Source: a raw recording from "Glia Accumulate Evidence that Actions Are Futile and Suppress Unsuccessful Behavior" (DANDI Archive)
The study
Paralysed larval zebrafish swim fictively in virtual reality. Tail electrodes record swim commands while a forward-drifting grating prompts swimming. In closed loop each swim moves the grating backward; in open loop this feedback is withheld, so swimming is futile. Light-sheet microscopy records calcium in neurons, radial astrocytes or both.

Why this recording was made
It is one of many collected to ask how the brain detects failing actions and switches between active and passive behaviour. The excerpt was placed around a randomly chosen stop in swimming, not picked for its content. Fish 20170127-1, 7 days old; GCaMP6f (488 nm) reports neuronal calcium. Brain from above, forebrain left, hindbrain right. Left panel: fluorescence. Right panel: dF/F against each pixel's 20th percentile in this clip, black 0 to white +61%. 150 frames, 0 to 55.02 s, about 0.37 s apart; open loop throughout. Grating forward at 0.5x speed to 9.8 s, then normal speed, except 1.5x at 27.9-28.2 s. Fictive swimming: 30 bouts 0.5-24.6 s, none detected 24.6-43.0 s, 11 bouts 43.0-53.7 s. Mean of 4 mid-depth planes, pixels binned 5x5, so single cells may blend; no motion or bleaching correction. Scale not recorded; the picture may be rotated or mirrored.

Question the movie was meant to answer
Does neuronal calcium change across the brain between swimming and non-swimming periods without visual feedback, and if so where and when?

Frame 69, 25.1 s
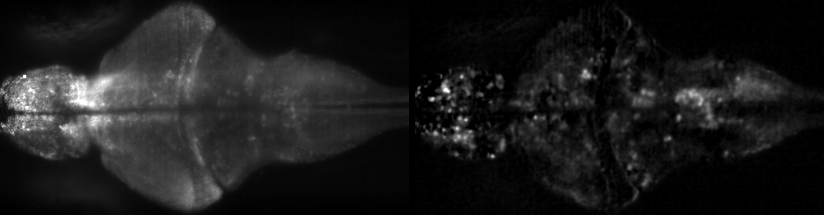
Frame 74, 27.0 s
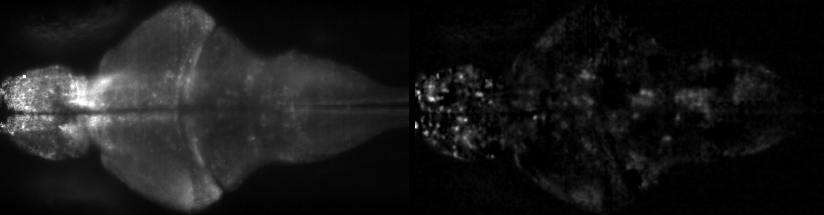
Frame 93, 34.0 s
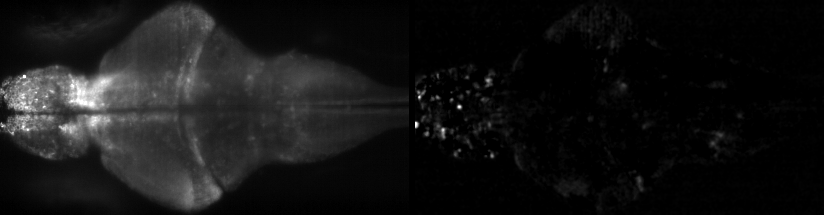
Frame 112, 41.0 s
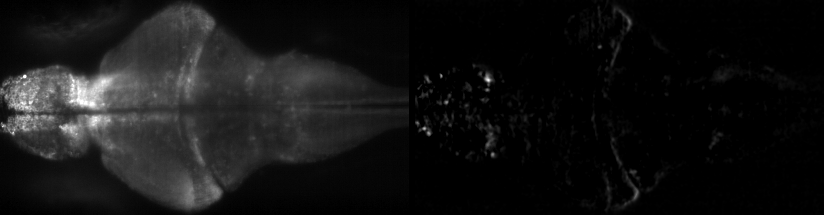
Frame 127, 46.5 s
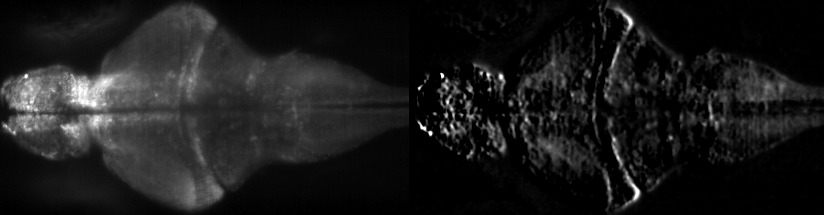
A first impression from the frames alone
A hindbrain group ramps only during passivity and collapses before swimming returns. Seen: while nearly all motor-related hindbrain is at its minimum, a lateral patch climbs from about 28-29.5 s and a midline-adjacent spot from 34-35 s. They peak together at 38.4-38.8 s and fade by 39.9-41.0 s, before bouts resume at 43.0 s, under constant drift. Inference: this could be a passive-state signal that is released before action returns. Alternatives are a gaze or turning-bias signal, since eye position was not recorded, or spontaneous activity.

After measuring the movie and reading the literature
Two hindbrain signals during a swimming pause
While a young zebrafish paused its futile swimming, spots near the hindbrain midline built up activity and reset without reliably leading to a swim, while a weaker patch further out stayed active for most of the pause; both resemble brain signals already described in these fish.

The decisive tests for the proposed brake - eye tracking, cell-type registration, silencing, and many pauses in this fish - could not be run. What follows separates what is seen from what is inferred.

Seen: swimming stopped at 24.6 s and most hindbrain activity sank. A midline-adjacent spot then climbed from about 33 s to +48% dF/F at 38.4 s and fell to baseline by 41 s, with image shift under 0.08 px. Three of three same-side midline sites peaked together. This is one event in one fish, but far above noise.

The lateral patch is a different signal. It starts about 27-28 s, plateaus at 10-13% and falls slowly; two thirds of its surround-subtracted rise remains at 41-43 s. It has a faint in-phase mirror and is no outlier on ramp scoring. So the two do not form one group that collapses before swimming.

A smaller event came earlier on the other side. One of three sites ramped, from 13% to 19%, and all three had fallen by 31.5-33 s. No swim was detected for 12.7 s. Running one detector on all five neuronal movies, comparable side-switching ramps appeared in one other fish, rec_15986373, at 37.0 and 41.8 s; three fish lacked them. In the pauses of the two fish, resets preceded the next swim by anything from 0.9 to 13.4 s. A release signal with a fixed relation to restart is therefore not supported, though small samples do not exclude a looser one.

Inferred: the midline sites most resemble gaze or turn-command activity. Near-midline cells that ramp for seconds before saccades are published, as is an oscillator that alternates with eyes fixed. Against this, weak same-time sites on the lower side blur the alternation at 30 s, and no eye record exists.

Also inferred: the lateral patch most resembles L-MO, lateral medulla neurons active in futility-induced passivity that suppress swimming. Lateral pairs in three of five neuronal fish rank above all mirrored pairs tested, but that test favours chosen sites, and two fish showed none. A one-sided gaze integrator remains possible.

Plane averaging and binning may blend cells and exaggerate one-sidedness, but would not generate the ramp. The single-stop excerpt leaves recurrence in this fish untested. The 2019 paper could not be opened; later papers suggest it covers L-MO. What is left as new is small: side-switching ramps within a futility pause, in two fish, with the circuit unidentified.

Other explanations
R1, passive-state signal released before action returns (first reader): about 0.07. For: the large reset precedes restart by 4.6 s; in rec_15986373 one reset precedes a bout by 0.9 s. Against: resets precede the next swim by 12.7 and 4.6 s here, and by 13.4, 9.4, 5.7 and 0.9 s in the second pause of rec_15986373, so no fixed lead; the lateral patch is still partly up at restart. The 12.7 s counter-example is a smaller event, so this weakens rather than excludes R1.
R2, lateral patch as one-sided gaze-integrator activity: about 0.3. For: one-sided, starts falling when the spot resets. Against: in-phase mirror here and pairs in two other fish.
R3, unrelated spontaneous activity: about 0.25. For: single large event. Against: three midline sites co-timed.
R4, visual drive: about 0.05. Grating constant from 28.2 s; the 27.9-28.2 s pulse is close to the lateral onset but 5 s before the spot's.
R5, imaging artefact: under 0.03 for the spot; the falling surround and 20th-percentile baseline do distort the lateral patch's apparent rise and 'fade'.

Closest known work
Nearest for the midline ramp: PMC8260785 (opened): near-midline, direction-selective cells rising for seconds before saccades. Differs: eyes tracked, no visual stimuli, no futility task.
Nearest for the lateral patch: PMC12889612 (opened): L-MO anticorrelated with swim vigour, oscillatory, phase-related to swim initiation. Differs: population averages.
PMC12265949 (opened): GABAergic L-MO persistently active after futile swims, suppresses swimming. Differs: pharmacology and averages.
PMC5608914 (opened): antiphase self-oscillating hindbrain population, persists with eyes fixed. Differs: mainly rhombomeres 2-3.
PMC4841782 (opened): side-selective turning regions. Differs: linked to turns.
PMC6936144, PMC8209155: abstracts only.
Left as new: only that side-switching ramp-and-reset can occur inside a futility pause, seen in 2 fish.

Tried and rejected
Motion or focus: rejected, shift within 0.08 px in the pause; 46-53 s moves by up to about 1.3 px. One co-ordinated group: rejected, different onset and decay. My earlier 'equal' mirror ramp: withdrawn; it is about a third as large and present at 1 of 3 sites. My earlier statement that no other movie has a midline ramp: withdrawn after one detector was run on all. It recovers the known spot (0.44), but no false-positive rate was measured and neighbouring sites are not independent: 10 sites in this movie, 8, 85, 36 and 6 in the others. Fixed lead to restart: not found; lateral half-fall is 42.9 s for restart 42.7 s in rec_15986373 (one side) and 51-53 s for 58.1 s in rec_15986378, both confounded by feedback or grating changes. Automatic clusters in rec_15986370 and rec_15986368 were midline or surround artefacts. Averaging: four planes and 5x5 binning can merge cells and depths, so 'spot' need not be one cell and the one-sided look could partly reflect tilt; it cannot create the time course. Excerpting: the clip, centred on one stop, contains one full pause, so recurrence in this fish is untested.

